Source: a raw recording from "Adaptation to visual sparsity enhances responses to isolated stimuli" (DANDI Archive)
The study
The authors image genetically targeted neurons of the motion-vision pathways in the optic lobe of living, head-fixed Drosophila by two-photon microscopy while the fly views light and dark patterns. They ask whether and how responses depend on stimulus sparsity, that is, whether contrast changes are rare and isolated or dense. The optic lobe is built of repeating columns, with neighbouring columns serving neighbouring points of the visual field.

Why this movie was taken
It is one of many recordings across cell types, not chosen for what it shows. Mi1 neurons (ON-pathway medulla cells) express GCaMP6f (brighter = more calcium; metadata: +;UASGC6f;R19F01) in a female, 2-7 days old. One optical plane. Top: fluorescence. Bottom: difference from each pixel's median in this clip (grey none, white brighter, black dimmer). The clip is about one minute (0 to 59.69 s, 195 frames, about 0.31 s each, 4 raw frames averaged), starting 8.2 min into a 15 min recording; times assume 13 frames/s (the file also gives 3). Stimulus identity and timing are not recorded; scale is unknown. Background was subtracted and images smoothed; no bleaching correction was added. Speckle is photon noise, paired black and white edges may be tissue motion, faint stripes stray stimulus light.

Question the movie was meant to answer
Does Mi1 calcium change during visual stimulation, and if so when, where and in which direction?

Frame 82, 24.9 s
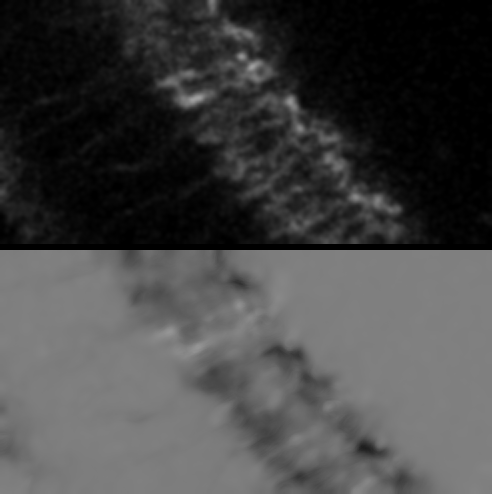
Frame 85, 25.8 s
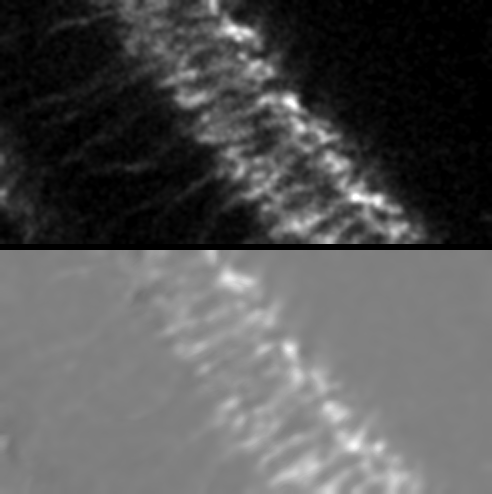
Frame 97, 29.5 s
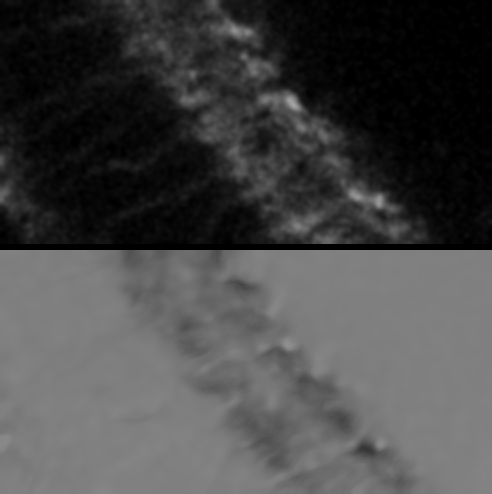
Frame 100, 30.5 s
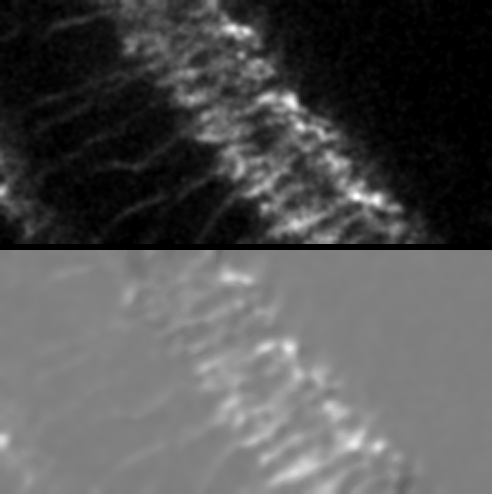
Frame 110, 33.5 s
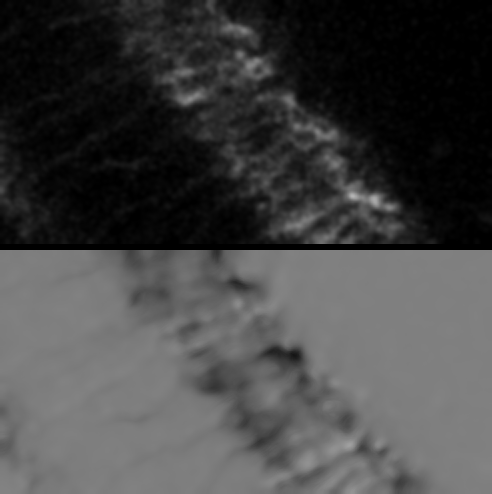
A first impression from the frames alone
One column-like Mi1 unit follows its own calcium timing, in both directions, against its neighbours. Seen: at 24.3, 33.8, 40.9, 42.5 and 44.3 s the unit is raised or near median while the columns just beyond it are well below. The sign reverses at 45.8 s, and probably at 49.2 s, when the unit is the low one, and it also dips strongly at 22.2 s. Its signal spans both dense margins, and a streak in one neurite appears to continue it. Established: columns sample neighbouring visual points, and Mi1 is roughly one per column. Inference: a reversing sign argues against a merely more excitable or brighter cell. It favours separate local contrast, or opponent input from neighbouring columns. The unit contains about two parallel streaks, so it could be one or two cells.

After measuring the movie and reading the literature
Single fly vision columns partly keep own time
One column-wide strip of Mi1 visual neurons, with its own feeding fibre, brightens and dims partly on its own schedule on top of a flicker shared by the tissue, and most strips measured in three flies do the same, as expected if each column sees its own point of the scene.

Mi1 neurons repeat about once per medulla column, and each column serves one point of the visual field. The test that would name the cause, comparison with the stimulus, cannot be run: the stimulus is not recorded. What follows is about timing and place; the visual cause is inferred.

The strip the reader noticed does keep partly its own time. At 24.3, 33.8, 40.9, 42.5 and 44.3 s it stands above its neighbours, and at 45.8 and 49.2 s below. The dip at 22.2 s is doubtful, being small and at a change of plane. With the shared signal removed, its two arbor margins agree at r = 0.93, where time-shifted controls reach 0.26 at most. Its neurite, which was not part of the measured region, follows at 0.57, while eight parallel lines give 0.18 or less. This is the shape of a Mi1 cell.

Motion is a serious rival, because the image drifts and two of the largest events fall in frames that match the reference poorly. But the margins agree equally well in the 60 of 110 most stable frames, and events at 42.5, 44.3 and 45.8 s lie among these. Axial motion could not be corrected. Averaging and smoothing could not join two distant margins and a neurite while sparing what lies alongside.

The strip is not special in kind. Cutting each band into fixed-width strips, 15 of 19 strips in three Mi1 movies matched their own other margin above the null and better than adjacent strips did: 6 of 7 here, 5 of 7 and 4 of 5 in the two others. Four failed, and in the first 21.5 s of this clip only 3 of 7 passed. Independence is also partial: contiguous strips correlate at 0.30 to 0.98 in the raw signal. The L5 movie was only viewed, so the claim is limited to Mi1.

The best explanation is ordinary retinotopy, local contrast on top of common drive, as in published Mi1 receptive fields mapped with independently flickering bars and in work outlining single Mi1 cells as regions. The reader was right that a reversing sign argues against a merely brighter or more excitable cell. Opponent input from neighbours is not shown: all contiguous pairs are positively correlated, and one opposing pair in another movie is about 66 px apart and could reflect opposite local contrast. One cell or two cannot be decided, though one neurite favours one.

Only the source's abstract was readable; the paper was not found. Nothing beyond expected columnar behaviour is left as new.

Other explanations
1. Motion or focus change as the whole cause (about 4%). For: a drift of about 12 px, a change of plane near 23 s, and poor structural match at 24.3 and 33.8 s. Against: in-plane shift terms explain 16% of the residual, agreement persists in 60 stable frames, and 42.5, 44.3 and 45.8 s pass the stability filter. Axial motion was not corrected.

2. Opponent input from neighbours (possible; at most 10% as a visible contributor). Against: raw correlations of all contiguous strips in the three movies are positive (0.30 to 0.98). For: two hand-placed columns in rec_16123753 have raw r = -0.33 and -0.44, but they are about 66 px apart, so not shown to be immediate neighbours. Negative residuals are partly forced by removing the band mean.

3. A simply brighter or more excitable cell (about 2%). Against: slope on the band is 0.77, and the residual goes both ways.

4. Stray light (below 1%). Against: the strip is oblique and continues into a neurite.

5. Spontaneous activity of single cells (about 8%). Cannot be excluded without stimulus timing.

One cell or two: cannot tell; the single neurite favours one.

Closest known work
PMC13211874 (passages opened): nearest. GCaMP6f two-photon imaging of Mi1 cells, with receptive fields from 5-degree bars changing contrast independently. Same: cell type, indicator, locally driven individual cells. Differs: axon terminals, known stimulus, averaged filters. Left as new: only a description of neighbour-to-neighbour time courses in raw clips, which those receptive fields already predict.

PMC6823504 (passages opened): two-photon imaging of Mi1 dendrites at about 13 Hz, five hand-drawn regions 'corresponding to different cells'. Differs: voltage and glutamate indicators, full-field or stochastic intensity stimulus.

PMC8371135 (not opened; abstract): contrast opponency among T5 inputs; not about Mi1.

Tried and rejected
Motion as the whole cause: shift regression leaves SD 0.126 of 0.138, and the stable-frame test keeps r = 0.93. A fixed lag: peak at zero lag, with a slight asymmetry that was not pursued. Column pitch from the mean image: weak, inconsistent peaks, so 'one column' rests on the strip and neurite. Hand-placed discs in the main movie gave mixed same-column residuals (-0.06, 0.86, 0.30, 0.45); these were followed by the systematic strip count, which still has failures: the strip at -58 in the main movie, at -114 and -78 in rec_16123753, and at 54 in rec_16123740. An earlier reading of the negative pair in rec_16123753 as adjacent columns is withdrawn. Processing: the recordings are one plane, 4 raw frames averaged, smoothed, background-subtracted. Averaging can blur timing below 0.31 s and smoothing can join close pixels, but neither would join two margins about 70 px apart and a neurite while leaving out the strips between; background subtraction acts on the whole frame. A one-minute excerpt cannot show stability over 15 min.

